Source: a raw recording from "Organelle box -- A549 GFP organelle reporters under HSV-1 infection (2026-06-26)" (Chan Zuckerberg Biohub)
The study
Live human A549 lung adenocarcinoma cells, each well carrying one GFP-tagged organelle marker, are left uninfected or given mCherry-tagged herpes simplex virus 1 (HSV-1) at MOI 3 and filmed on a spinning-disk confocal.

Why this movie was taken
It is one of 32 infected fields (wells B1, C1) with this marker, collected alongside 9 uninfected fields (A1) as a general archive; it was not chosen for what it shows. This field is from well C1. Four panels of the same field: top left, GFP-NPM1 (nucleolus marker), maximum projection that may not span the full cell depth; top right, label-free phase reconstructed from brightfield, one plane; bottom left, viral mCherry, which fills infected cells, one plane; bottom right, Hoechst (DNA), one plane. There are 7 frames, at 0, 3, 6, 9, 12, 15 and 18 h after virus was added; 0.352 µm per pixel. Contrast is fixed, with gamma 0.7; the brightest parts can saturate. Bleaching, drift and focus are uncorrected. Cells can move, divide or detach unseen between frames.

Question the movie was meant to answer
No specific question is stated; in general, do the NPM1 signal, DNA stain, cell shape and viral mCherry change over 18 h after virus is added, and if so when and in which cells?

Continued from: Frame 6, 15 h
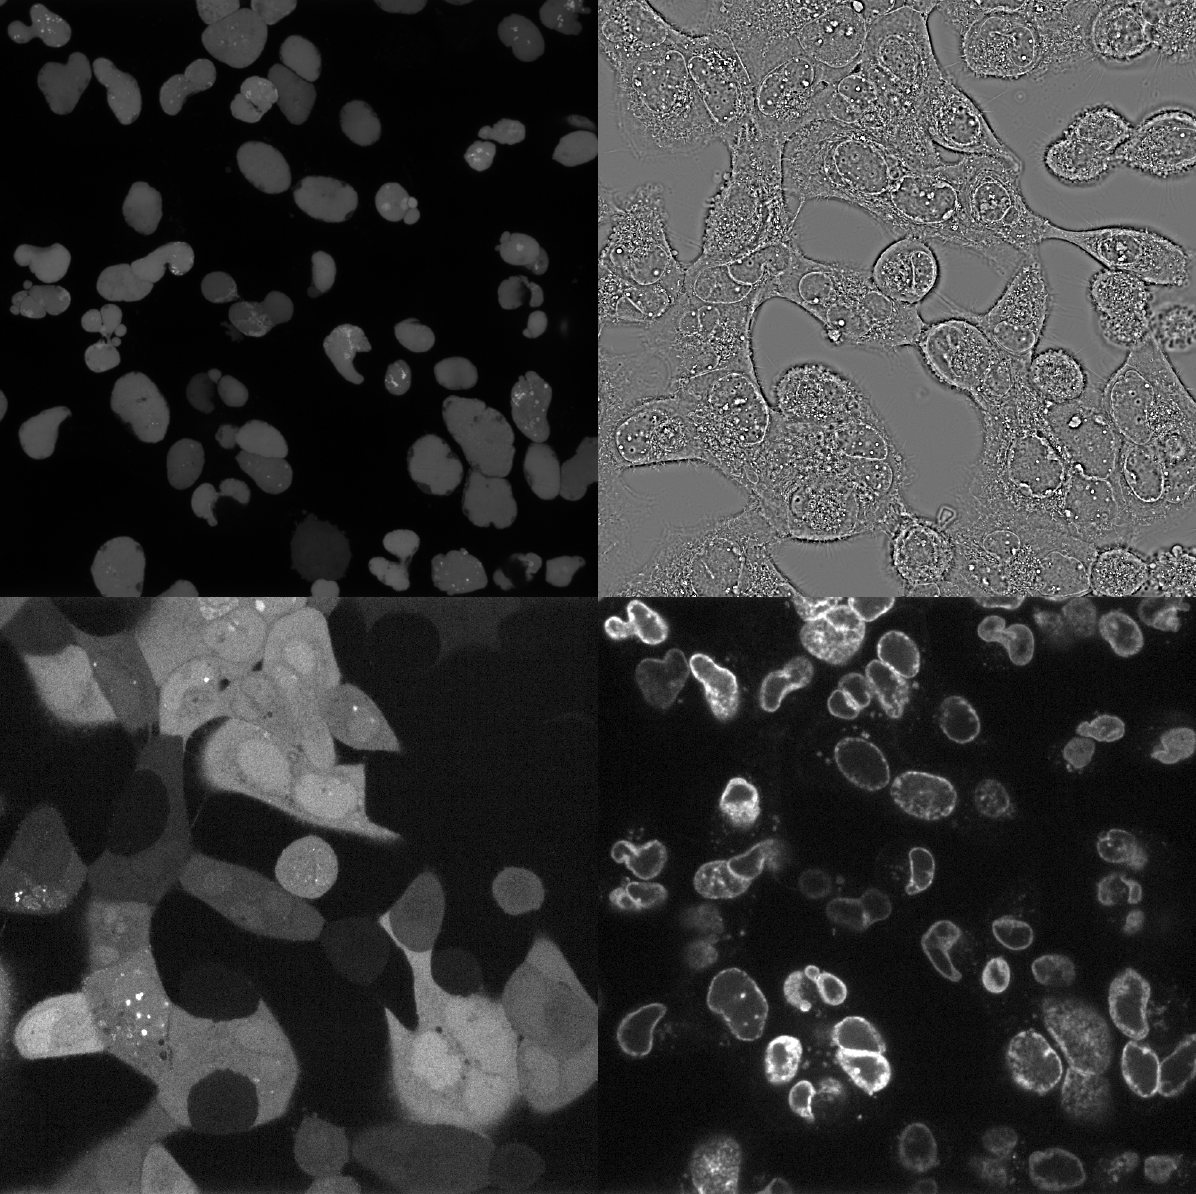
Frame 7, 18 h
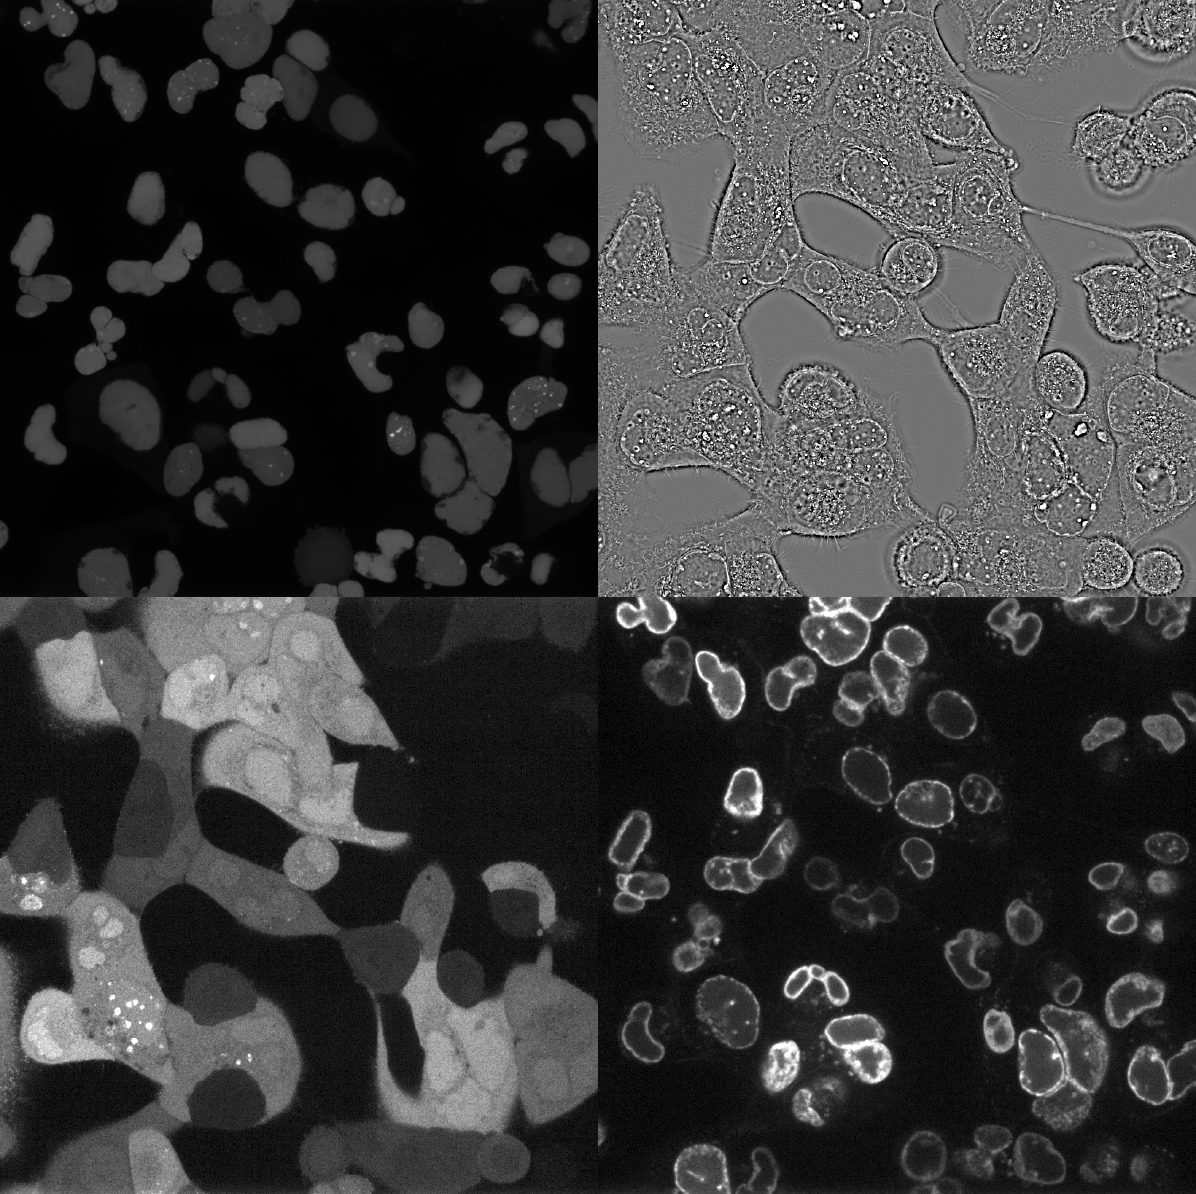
HSV-1 reporter expression is still spreading, and about nine in ten nuclei now lie in positive cells: the small-nucleus cell above the punctate cell has brightened, and its nuclei now clearly outshine the cytoplasm. Already bright cells change less, suggesting slowing accumulation. The mCherry step between those two cells, obvious at 15 h, has gone, but they probably have not fused. Cytoplasmic NPM1 newly released in the punctate cell stops sharply at their border, where a boundary also persists in phase, so the dimmer cell more likely caught up.

NPM1 now faintly fills the cytoplasm of at least four cell areas: the punctate cell, the pointed cell at the edge of the upper mCherry-positive group, a cell at the lower-left edge, and an area with adjoining rimmed nuclei at lower right. It remains strongest in their nuclei, and was near background in their cytoplasm at 15 h. Reduced nuclear retention or import, or a leaky envelope, could explain this; nucleolar dispersal alone would not. In other cells HSV-1 dilates nuclear pores by 12–16 h (PMC6584977). Most other nuclei still confine NPM1, with only small residual foci.

At right, a spindle-shaped cell has shortened onto a long thin tether, and neighbouring cells have rounded further. Total gap area has hardly changed, so retraction is now local. It still occurs where mCherry is weak or absent, so its cause remains unresolved.

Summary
NPM1 normally concentrates in nucleoli while exchanging with the nucleoplasm. HSV-1 takes over the same nucleus, where replication compartments, known from other work but not labelled here, push host chromatin outward (PMC6832731), and the viral protein UL24 helps to disperse NPM1 (PMC3019417). At 0–3 h no cell showed mCherry. Many nuclei had bright, lobed nucleoli, others were NPM1-diffuse and became more numerous by 3 h, and a few cells appeared to be dividing. At 6 h one angular cell area became clearly and a few others barely mCherry-positive, gaps opened in the monolayer, and several nuclei looked hollow in Hoechst. At 9–12 h positive cells rose from about a third to more than half of nuclei, and chromatin moved to rims or clumps while nucleolar NPM1 dimmed at different rates. By 15 h most cells carried reporter and bright nucleoli were scarce. By 18 h brightening had slowed in the earliest cells, many nuclei were DNA rims around smooth NPM1 with small residual foci, and NPM1 faintly filled the cytoplasm of several cells. The simplest account is asynchronous infection progressively reorganising nuclei, with cell retraction alongside.

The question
Largely answered. All four readouts change. mCherry is first detectable at 6 h, spreads by 9 h and is widespread at 15–18 h. Chromatin hollowing begins by 6 h, in cells with and without detectable mCherry, and is common at 12–18 h. Weak nucleoli may begin to fade by 3 h; bright nucleoli dim progressively and are largely dispersed by 15 h, earlier on average in mCherry-positive cells, though some dark cells also lose them. Gaps grow from about 1% to 15% of the field between 3 and 9 h, then level off; retraction does not track mCherry cell by cell. In two uninfected fields nucleoli stay bright, chromatin does not hollow and gaps close over 18 h, while two other infected fields, one from each infected well, repeat the nuclear changes. This argues against bleaching or focus alone and links the changes to infection at the level of wells. Because the uninfected fields come from one well and start sparser, and some cells were NPM1-diffuse at 0 h, attribution in single dark cells remains uncertain.

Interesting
1. Chromatin displacement can precede complete NPM1 dispersal (the punctate cell, 12–15 h), and late NPM1 occupies the DNA-poor nuclear interior. NPM1 may enter replication compartments or simply fill the available nucleoplasm. The order is moderately sure in that cell, but the location is uncertain because NPM1 is projected and Hoechst is one plane. Image z-stacks every 10 minutes with ICP8 labelling, with and without a viral DNA polymerase inhibitor.

2. NPM1 reaches the cytoplasm late: in the oval cell that rounds near the lower edge by 15 h, where nuclear NPM1 falls about fourfold and mCherry stops rising, and faintly in at least four spread cell areas by 18 h. All keep DNA rims, unlike dividing cells, and a second field of this well shows the same. Envelope leakage, dilated pores or altered transport could explain it. The signal is fairly sure, the mechanism is not. Co-express an inert nuclear reporter and stain lamin: leakage should release both proteins.

3. The punctate cell's bright mCherry spots grow at 12–18 h and mostly overlie the nucleus, in its DNA-poor interior; similar spots occur in another field of this well. They may be reporter aggregates or bodies in which viral or host proteins gather. The position is moderately sure, the identity unknown. Photobleach spots to test exchange, and co-stain ICP8 and protein-aggregate markers in z-stacks.

